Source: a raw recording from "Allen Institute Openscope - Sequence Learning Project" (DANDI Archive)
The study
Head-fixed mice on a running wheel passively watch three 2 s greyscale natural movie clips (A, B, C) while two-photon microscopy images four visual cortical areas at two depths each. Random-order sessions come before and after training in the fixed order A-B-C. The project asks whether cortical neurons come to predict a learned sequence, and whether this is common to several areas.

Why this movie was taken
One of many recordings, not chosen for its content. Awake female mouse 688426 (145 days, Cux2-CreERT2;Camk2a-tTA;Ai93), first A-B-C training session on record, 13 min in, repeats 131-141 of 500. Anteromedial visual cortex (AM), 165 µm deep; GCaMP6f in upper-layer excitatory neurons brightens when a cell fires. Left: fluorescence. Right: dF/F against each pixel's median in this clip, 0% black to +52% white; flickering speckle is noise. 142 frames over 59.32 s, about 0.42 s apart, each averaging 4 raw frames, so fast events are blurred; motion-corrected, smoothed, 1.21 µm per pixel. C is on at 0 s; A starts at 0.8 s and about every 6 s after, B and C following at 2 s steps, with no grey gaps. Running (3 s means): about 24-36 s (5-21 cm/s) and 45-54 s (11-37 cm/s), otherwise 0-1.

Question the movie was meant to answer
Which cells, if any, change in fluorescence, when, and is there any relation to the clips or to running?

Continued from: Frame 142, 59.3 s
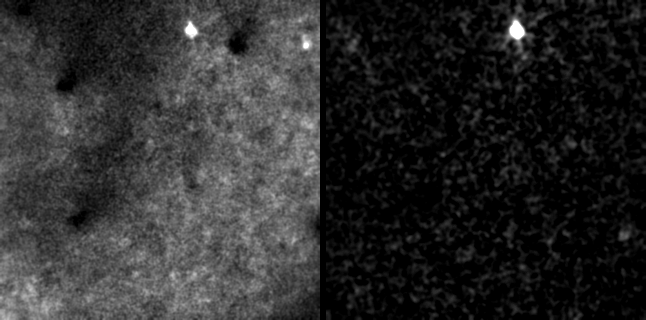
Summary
AM's upper-layer excitatory neurons encode input in sparse bursts: spikes admit calcium, GCaMP6f brightens, and the signal fades as firing stops and calcium is cleared. Small sets of cells took turns through all three clips, usually for about a second or less. Two neurons followed early A. One below the upper vessel fired in all ten A passes, rising about 0.4-0.9 s in, most weakly in the last three. A second at the nearby edge fired slightly earlier, clearly from the second pass on and weakly in the last. A dim cell above the lower vessel rose late in B in about eight of ten passes, and a mid-field cell marked the B-to-C switch at 5.0, 16.8, 40.8 and 53.0 s. One distant neuron was silent for 26 s, burst repeatedly through both running periods and was quiet between and after them. Many other cells fired strongly without a steady clip relation. The strongest bursts filled thin processes, probably dendrites. The patch brightened by about 6% at 43.3-44.6 s, just before running, but showed no sustained rise during it.

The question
The movie answers this fairly well. Clip links are clear for the two A cells and good for the weaker late-B and B-to-C cells, and all held both still and running. The main A cell rose after A began (for example from silence at 42.9 s to strong at 43.8 s), favouring a visual response over anticipation. Running is linked to one distant neuron: strongly raised in about 70% of running frames and 3% of still ones, at every clip phase. Its second bout of activity began just before the reported run, so arousal may be the driver. Two bouts alone are weak evidence, but a cell at the matching place in the next day's recording again fired during running and stayed silent during rest. In other work, AM contains cells both raised and suppressed by running, with activity lower on average during visual stimulation [PMC8967903]. That is consistent with single-cell effects without patch-wide activation. Prediction cannot be judged from a fixed order alone.

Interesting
1. The main A cell has a close neighbour that joined it only in the first and fourth A passes. They may share some input while the neighbour has a higher threshold or other preferred images. I am confident there are two cells. Averaging both over all 500 repeats, compared with distant pairs, would test shared input.

2. The upper neuron fired early in some B passes (15.1, 39.5, 57.2 s) and some C passes (41.2, 53.0, 59.3 s), and once as A began. A cell at the matching place in this mouse's random-order session, before training, fired early in most B presentations, including two after a grey screen, and in some C ones. Tuning to images in both clips is therefore likelier than B priming C. I am moderately confident it is the same cell. Comparing B and C after each preceding clip, before and after training, would show whether sequence adds anything.

3. A compact spot beside the upper vessel stayed very bright but absent from dF/F. At deeper planes in this mouse's other recordings, four days earlier and one day later, the same place holds a bright body with branching processes. It is therefore probably part of an indicator-filled neuron rather than lipofuscin. Whether it is unhealthy is a guess; a depth stack and histology could tell.

